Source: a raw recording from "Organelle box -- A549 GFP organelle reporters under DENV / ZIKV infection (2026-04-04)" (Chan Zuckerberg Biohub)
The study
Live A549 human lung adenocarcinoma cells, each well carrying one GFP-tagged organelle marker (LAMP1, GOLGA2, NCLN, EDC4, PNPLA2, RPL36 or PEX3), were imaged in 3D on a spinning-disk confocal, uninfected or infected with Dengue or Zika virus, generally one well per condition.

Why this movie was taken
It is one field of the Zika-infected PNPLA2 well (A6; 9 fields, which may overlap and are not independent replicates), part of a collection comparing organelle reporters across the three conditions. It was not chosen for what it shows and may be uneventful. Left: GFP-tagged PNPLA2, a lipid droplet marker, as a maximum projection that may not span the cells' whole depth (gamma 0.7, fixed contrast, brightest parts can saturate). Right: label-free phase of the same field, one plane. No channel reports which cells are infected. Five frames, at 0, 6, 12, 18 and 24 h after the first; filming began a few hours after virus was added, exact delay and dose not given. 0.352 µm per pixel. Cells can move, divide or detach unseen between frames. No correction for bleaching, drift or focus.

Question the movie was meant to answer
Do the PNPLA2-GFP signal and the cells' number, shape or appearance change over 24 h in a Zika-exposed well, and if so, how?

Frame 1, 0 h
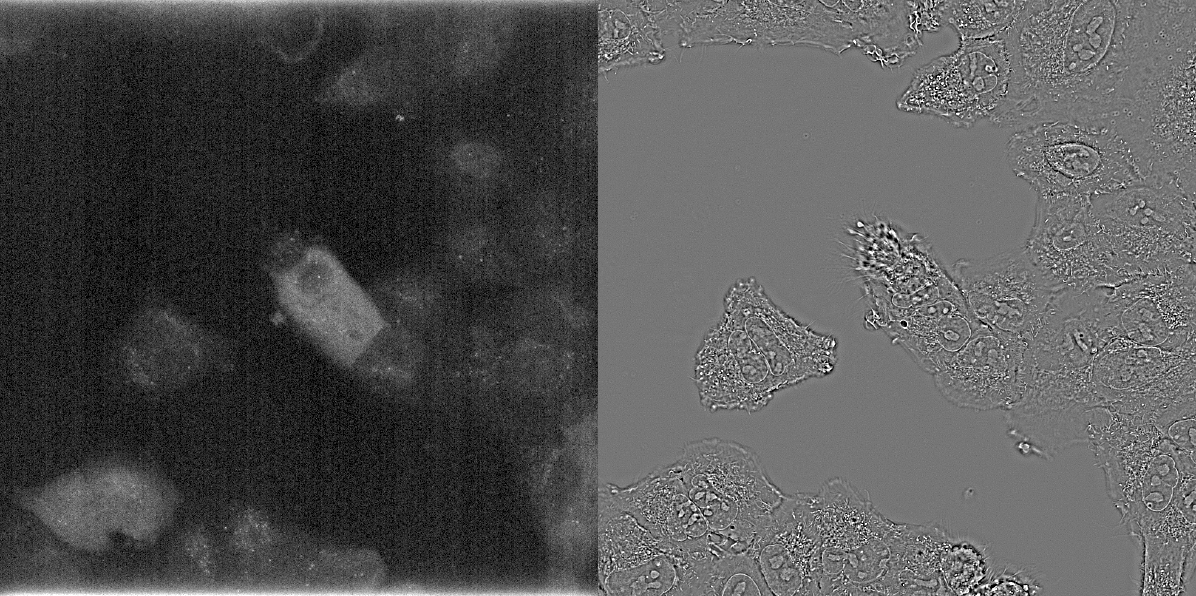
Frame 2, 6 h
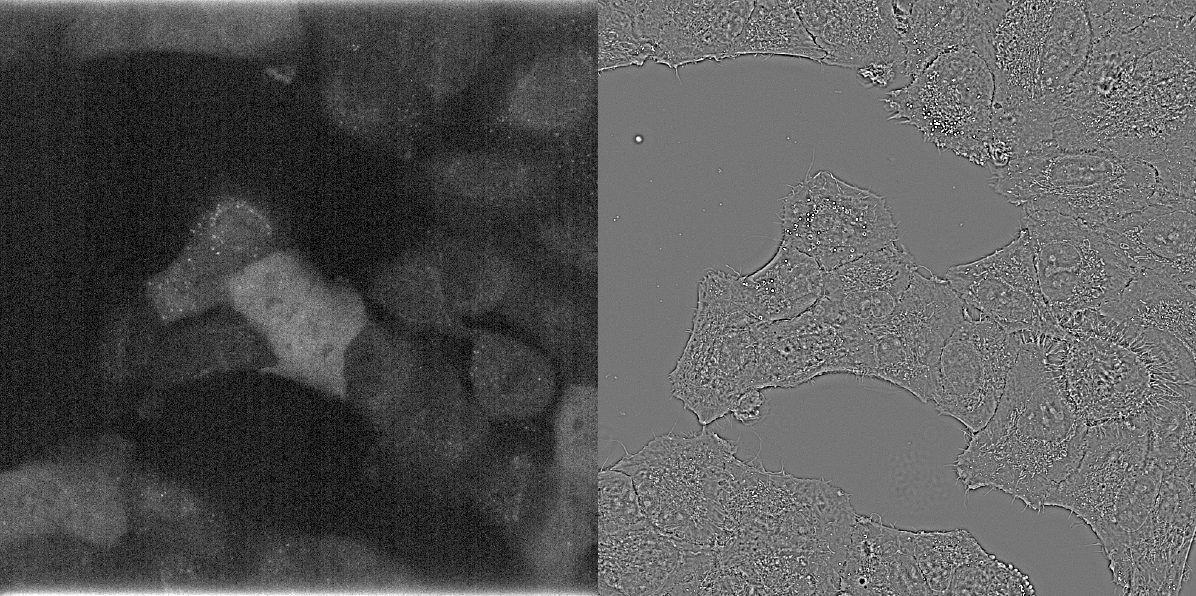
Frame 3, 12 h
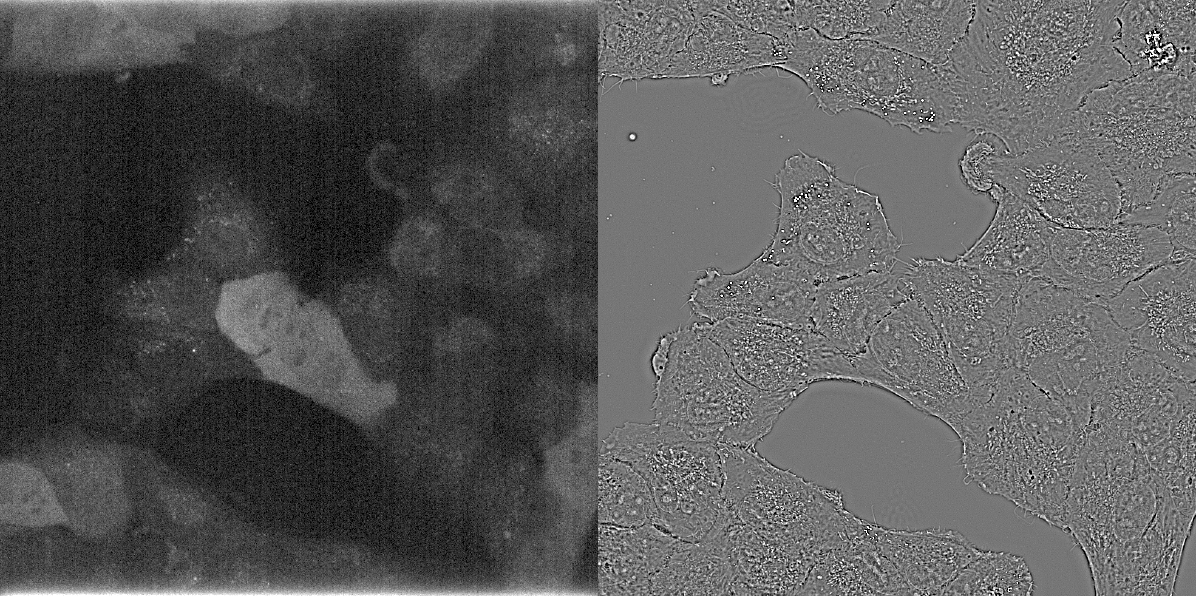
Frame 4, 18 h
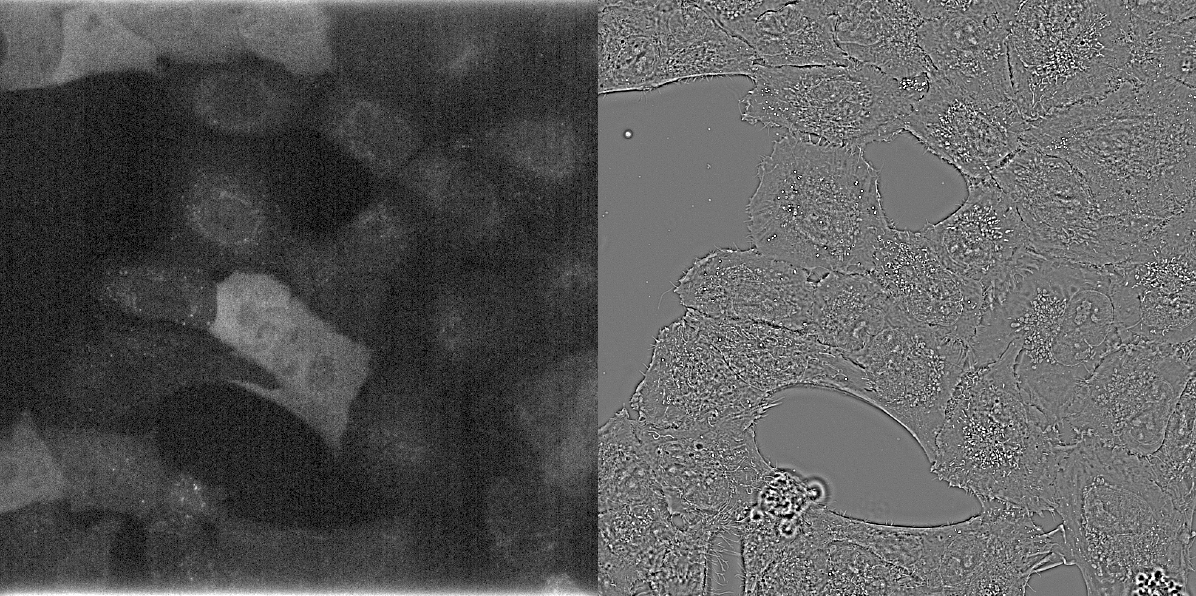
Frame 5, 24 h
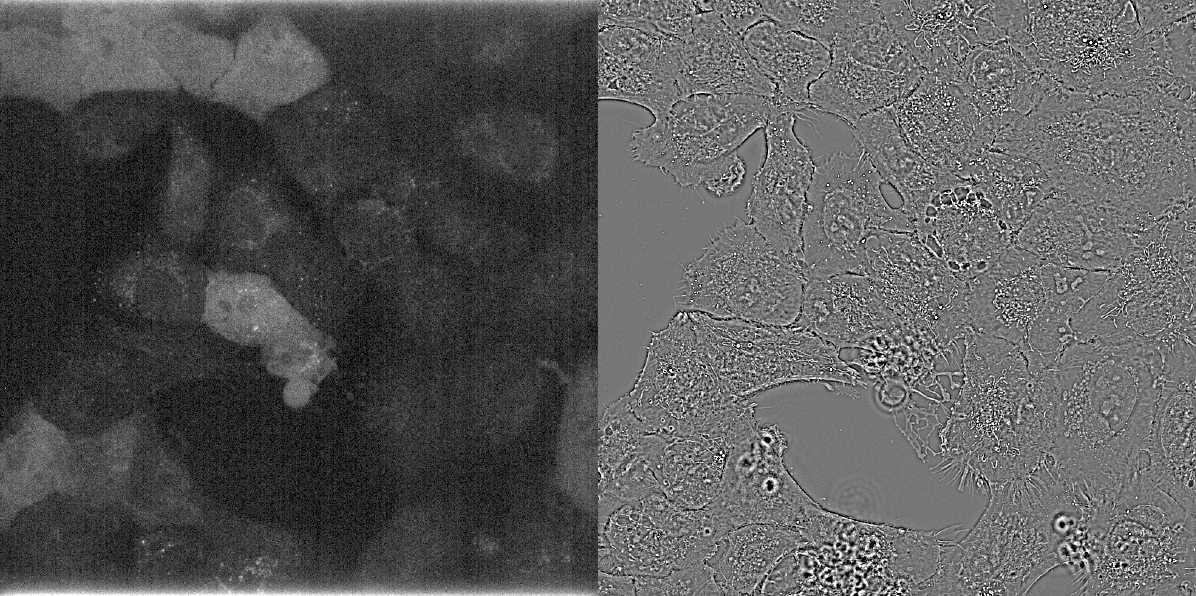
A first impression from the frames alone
Both bright partners gain PNPLA2 puncta while only one collapses. Seen: at 18 h both cells hold nearly uniform PNPLA2. At 24 h the cell beside the lower opening is narrow, lumpy and blebbed. Both cells now carry bright puncta, including a few in the partner that stays spread. Known: this lipase can move from cytosol or ER to droplet surfaces. Inference: puncta in a still-flat cell suggest that relocation need not follow collapse and could be an early stress or droplet-building response. Aggregation or lysosomal capture of the tagged protein is equally open. There is one pair and a 6 h gap, so the order of events is unresolved.

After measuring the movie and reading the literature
Fat-digesting enzyme turns spotty beside a dying cell
In one pair of lung cells in a Zika-exposed well, a tagged fat-digesting enzyme that looked almost even at 18 h showed small bright spots in both cells at 24 h, one cell shrivelling and the other still flat, but the same pair was already spotty at 0 h, so a link to dying or to the virus is untested.

What cannot be tested comes first: no infection, droplet, lysosome or death marker, no z-stack, six-hour gaps, and a last frame that leaves the flat partner's fate unseen. The claim concerns one pair and one interval.

The observation holds. At 18 h the two bright PNPLA2-GFP cells form an almost even sheet. At 24 h the cell beside the opening has gone from about 957 to 445 µm² and is lumpy and blebbed; its partner has not shrunk (537 to 656 µm², hand-drawn). Compact spots rise from 2 to 10 in the partner and 0 to 7 in the collapsing cell, with at most one inverted noise peak in either. The brightest spot is in the flat partner, nothing is clipped, and sharp artificial spots planted in the 18 h frame are mostly recovered.

Several measurements go against a collapse-linked reading. The pair already had nine spots at 0 h, seven within one cell-sized disc, and isolated ones at 12 h; 18 h is its cleanest frame. In the looser disc count the partner's rise is 4 to 8. Only some of its spots sit in the granule-rich juxtanuclear zone. Slightly blurred artificial spots vanish, and dim cells also showed 1.3 times more spots at 24 h, so a local focus change, or a projection that did not cover the cell's depth, could have produced part of the change.

For the reading: among 121 cell-sized discs over bright regions of six movies, only three reach six spots, all from this pair, and the 24 h partner is the highest. None of 32 uninfected discs does. But discs revisit the same few cells, and there is one well per condition, so this does not implicate Zika. No comparable pair was seen in the other five movies. Spots in dying bodies recur, in two others here and two in a Dengue field, while several lumpy bodies lack them, so spots in the collapsing cell are unremarkable.

Known biology permits a plain account: GFP-tagged ATGL has cytosolic and droplet pools that shift with metabolism (PMC11721518; PMC3669214), and droplets accompany apoptosis elsewhere. Zika reports disagree on droplets. I favour spots that come and go in this pair, coinciding with a neighbour's death (about 45%), over an early stress response (20%), lysosomal capture or aggregation (20%) and local focus (13%). These are judgements, not measurements. The record reports nothing on it, and no accompanying paper was found.

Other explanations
1. Early stress or droplet-building response before collapse (first reader), about 20%. For: flat cell, same interval, 3 strong spots, 0/32 uninfected discs. Against: 7-spot disc at 0 h with no collapse for 18 h or more; n = 1; fate unfilmed; area did not fall; the uninfected discs come from few cells.
2. Lysosomal/autophagic capture or aggregation of the tagged protein, about 20%. For: stronger spots sit at the juxtanuclear granule field; cells are the brightest. Against: most equally bright discs elsewhere have none; no marker.
3. Local focus or projection range, about 13%. For: modest blur removes injected spots; the projection may not span the cell and a dying neighbour can change cell height; dim-cell spot density also rose 1.3-fold. Against: sharp spots were visible in dim cells at 18 h, and 1.3-fold is smaller than the partner's rise.
4. Noise, compression or saturation, under 2%: 18 bright versus 1 dark peak, no clipping.

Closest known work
Nearest: PMC11721518 (opened, passages): GFP-ATGL (=PNPLA2) in U2OS has cytosolic and droplet pools, and droplet localisation changes with starvation and DFCP1; same protein and relocation, but no virus or dying neighbour. What is left as new is only the single flat/collapsing pair.
PMC3669214 (opened, passages): GFP-ATGL targets droplets in oleate-fed HeLa; PNPLA-family constructs coexist in cytoplasm and on droplets; fixed cells, no virus.
PMC9992922 (opened, passages): Zika raises droplets and lowers ATGL protein at 48 h in neural cells; fixed, population level.
PMC7381349 (opened, passages): Zika reduces droplet number in Huh-7 (24 h protocol); opposite direction.
PMC4722626 (opened, abstract only): droplets rise alongside apoptosis markers in renal cancer cells; no ATGL imaging, no virus.
PMC7316345 (not opened, abstract): ATGL in hepatitis C assembly.
PMC10754076 (not opened, abstract opening): flavivirus gathers ER near the nucleus; a lead for the GFP-poor zone, untested.

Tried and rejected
A strict z-score count on a high-brightness mask found only 3 spots at 24 h and dropped the collapsed cell; replaced by a fixed DoG threshold with a dark-peak control. Noise and saturation rejected. Whole-field defocus unlikely, local defocus not excluded. Brightness-mask totals mix in dim neighbours at mask edges; same-size discs reduce but do not remove this, and discs repeat the same cells over time, so 121 is not 121 cells. The phase-variance search for dying cells also picked up edges, a vesicle and vacuolated cells. Not possible here: z-stack check, droplet/lysosome/caspase/infection labels, finer time steps, later fate of the partner.

